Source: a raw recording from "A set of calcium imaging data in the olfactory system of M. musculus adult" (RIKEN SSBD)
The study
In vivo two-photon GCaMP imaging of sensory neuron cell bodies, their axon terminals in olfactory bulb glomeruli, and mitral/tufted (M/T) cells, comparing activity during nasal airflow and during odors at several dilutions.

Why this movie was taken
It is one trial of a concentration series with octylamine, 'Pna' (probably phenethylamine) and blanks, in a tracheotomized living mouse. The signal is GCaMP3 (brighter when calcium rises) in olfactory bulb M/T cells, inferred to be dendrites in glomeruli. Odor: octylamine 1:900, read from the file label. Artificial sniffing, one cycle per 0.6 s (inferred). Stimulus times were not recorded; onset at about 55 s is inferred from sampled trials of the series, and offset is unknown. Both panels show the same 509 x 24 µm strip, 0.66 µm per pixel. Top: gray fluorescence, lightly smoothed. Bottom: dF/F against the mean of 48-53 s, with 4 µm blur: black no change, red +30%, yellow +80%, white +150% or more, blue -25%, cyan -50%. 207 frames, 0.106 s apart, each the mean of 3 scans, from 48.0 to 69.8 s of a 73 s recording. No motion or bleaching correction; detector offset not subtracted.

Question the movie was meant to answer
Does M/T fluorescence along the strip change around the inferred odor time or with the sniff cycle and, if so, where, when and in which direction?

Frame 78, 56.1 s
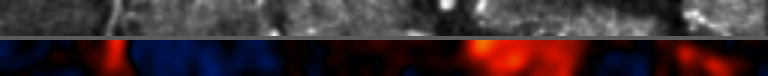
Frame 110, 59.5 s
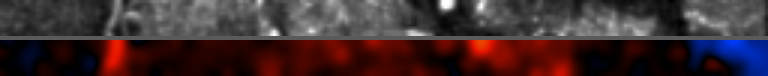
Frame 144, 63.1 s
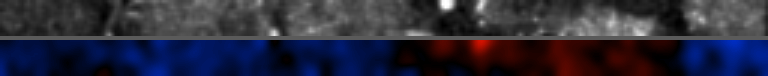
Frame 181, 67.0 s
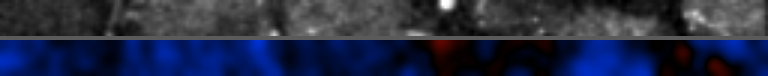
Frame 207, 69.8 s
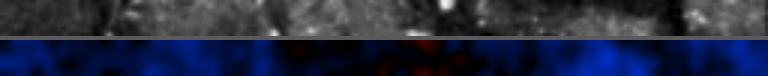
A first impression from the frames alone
A glomerulus driven in the blank is held flat or slightly low during octylamine, then bursts for about one sniff as the odor probably ends. Earlier notes measured this glomerulus rising at 61.1 s, peaking near +23% at 61.4 s and back near baseline by 61.7-61.8 s, just as the central neuropil lost its sniff pulses. The sampled frames show it low at 59.7-61.0 s and weakly raised at 61.7 s. The summary records excitation here in the blank (about 56-62 s) and in both phenethylamine trials, but not during octylamine, and no burst after 1:100. Inference: octylamine removes a carrier- or flow-evoked drive, through receptor antagonism or interneuron inhibition, and the burst is its unmasking at offset. Antagonism between odors is known from other work, but this movie cannot show which level is responsible.

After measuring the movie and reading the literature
Smell glomerulus flashes for one sniff at odor-off
In one mouse, a smell-relay station that responds strongly in the single no-odor trial responds less during odors, then flashes for one sniff when the odor apparently stops (clear in 3 of 4 odor trials, weak in the fourth, absent in the no-odor trial); the cause is untested.

What cannot be tested comes first. No valve log, flow-only switch, presynaptic recording or repeat exists here, so the cause of the burst is open.

The burst itself is real. In octylamine 1:900 the broad glomerulus beside the thin process rises from -9% at 61.0 s to +24% at 61.3 s and is below zero by 61.8 s, against a baseline sd of 4.7%. The sniff-to-sniff jump is the largest of 34 in the trial. It is also the largest in both phenethylamine trials, which peak at +48%, and second largest but small in octylamine 1:100. The blank shows no jump. The count is therefore 3 of 4 odor trials clear, 1 weak, 0 of 1 blank, in one glomerulus of one mouse. Motion, saturation and duplicated frames do not explain it; averaging three scans, blurring and excerpting could not create it. In 4 of 4 odor trials the peak matches that trial's own sniff rhythm within 0.07 s, so it is carried by the first inhalation after about 61.1 s.

In the blank the same glomerulus is driven from 56.2 to about 62.5 s, so it responds to something in the delivered air. It is less active in 4 of 4 odor trials. The burst's jump resembles the blank's onset jump, in this glomerulus (22 to 31 against 29 points in the 3 clear trials) and in the left region (9 to 11 against 10). It looks like a fresh start of the blank stimulus.

Two readings fit this almost equally. The odor may mask the air-borne drive, whose release is the burst (about 42%). Or switching the odor off may send one sniff of altered flow or blank-line air (about 38%). Against masking: the next sniff has no new pulse in 4 of 4 odor trials, the far glomerulus also rises on that sniff in 4 of 4 although blank onset hardly moves it, and the step at 56 s that should show the masked drive arriving is only 1.6 sd in the main movie. Against switching: the burst depends on the odor and nearly vanishes at octylamine 1:100. Post-inhibitory rebound (about 15%) is less likely, since the largest bursts followed mild excitation and the most suppressed trial burst least. The one-second difference between blank and odor timing is unexplained.

The nearest paper opened, PMC3578271, reports offset responses in juxtaglomerular neurons; PMC7335155 reports antagonism between odors. What remains is a one-sniff M/T example in a blank-responsive glomerulus. The probable source, Iwata et al. 2017, could not be opened and may plot these traces.

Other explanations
(1) Switching the odor off delivers a brief flow change or puff of blank-line air, carried in by one sniff: about 38%. For: time common to 4 of 4 odor trials; left region rises in 3 of 4 and far glomerulus in 4 of 4 on the same sniff; steps match blank onset; one-sniff duration with nothing on the next sniff. Against: size depends on odor, nearly absent at octylamine 1:100; no such event in the blank at either its apparent end or 61.3 s; the far glomerulus rise may be simple odor washout in the 3 trials where it was suppressed. The match to sniff phase excludes only a direct clock-timed pressure artefact.
(2) Post-inhibitory rebound or circuit OFF response: about 15%. For: OFF cells known in this layer; the next sniff is blunted. Against: the 2 largest bursts followed mild excitation, the most suppressed trial (octylamine 1:100) burst least.
(3) Passage through an effective low odor concentration: about 3%. Against: no comparable burst at onset in 4 of 4; same size across a 27-fold Pna dilution.
(4) Motion, light, averaging, blur, excerpt or duplicated frames: under 2%.

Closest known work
Nearest: PMC3578271 (opened, passages): mouse juxtaglomerular neurons with calcium transients at odor offset, confirmed by varying odor duration. Same: OFF transient in the glomerular layer. Left as new here: a glomerular M/T signal that responds in the blank and bursts for one artificial sniff at apparent odor-off; its cause is not shown.
PMC7335155 (opened, passages): widespread antagonism between odors in sensory axons and cell bodies; no offset burst in the passages read.
PMC8059884 (opened, passages): M/T suppression nearly always accompanied by reduced glutamate input; no offset burst in the passages read.
PMC8127944 (opened, passages): includes 1 s after plumes because inhibition can cause rebound in tufted cells.
PMC11908152 (opened, passages): M/T glomeruli suppressed by odor at rising concentration.
PMC13116878 (opened, passages): airflow-driven glomerular activity; summarizes Iwata 2017.
PMC6597857, PMC5915184: openings only.

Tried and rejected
Motion, saturation, whole-field light change, duplicated frames: rejected. Clock-timed pressure spike: disfavoured. Plain continuing unmasking: fails alone, because the next sniff lacks a pulse in 4 of 4. An unmasking effect private to this glomerulus: weakened by the left and far regions rising on the same sniff. The 56 s step as proof of a shared drive: weak, 1.6 sd in the main movie. Gray-panel percentages (main +46, Pna +95 to +98) are about twice those of the dF/F panel, presumably display black level; dF/F values are quoted. Last literature search refused, allowance spent.

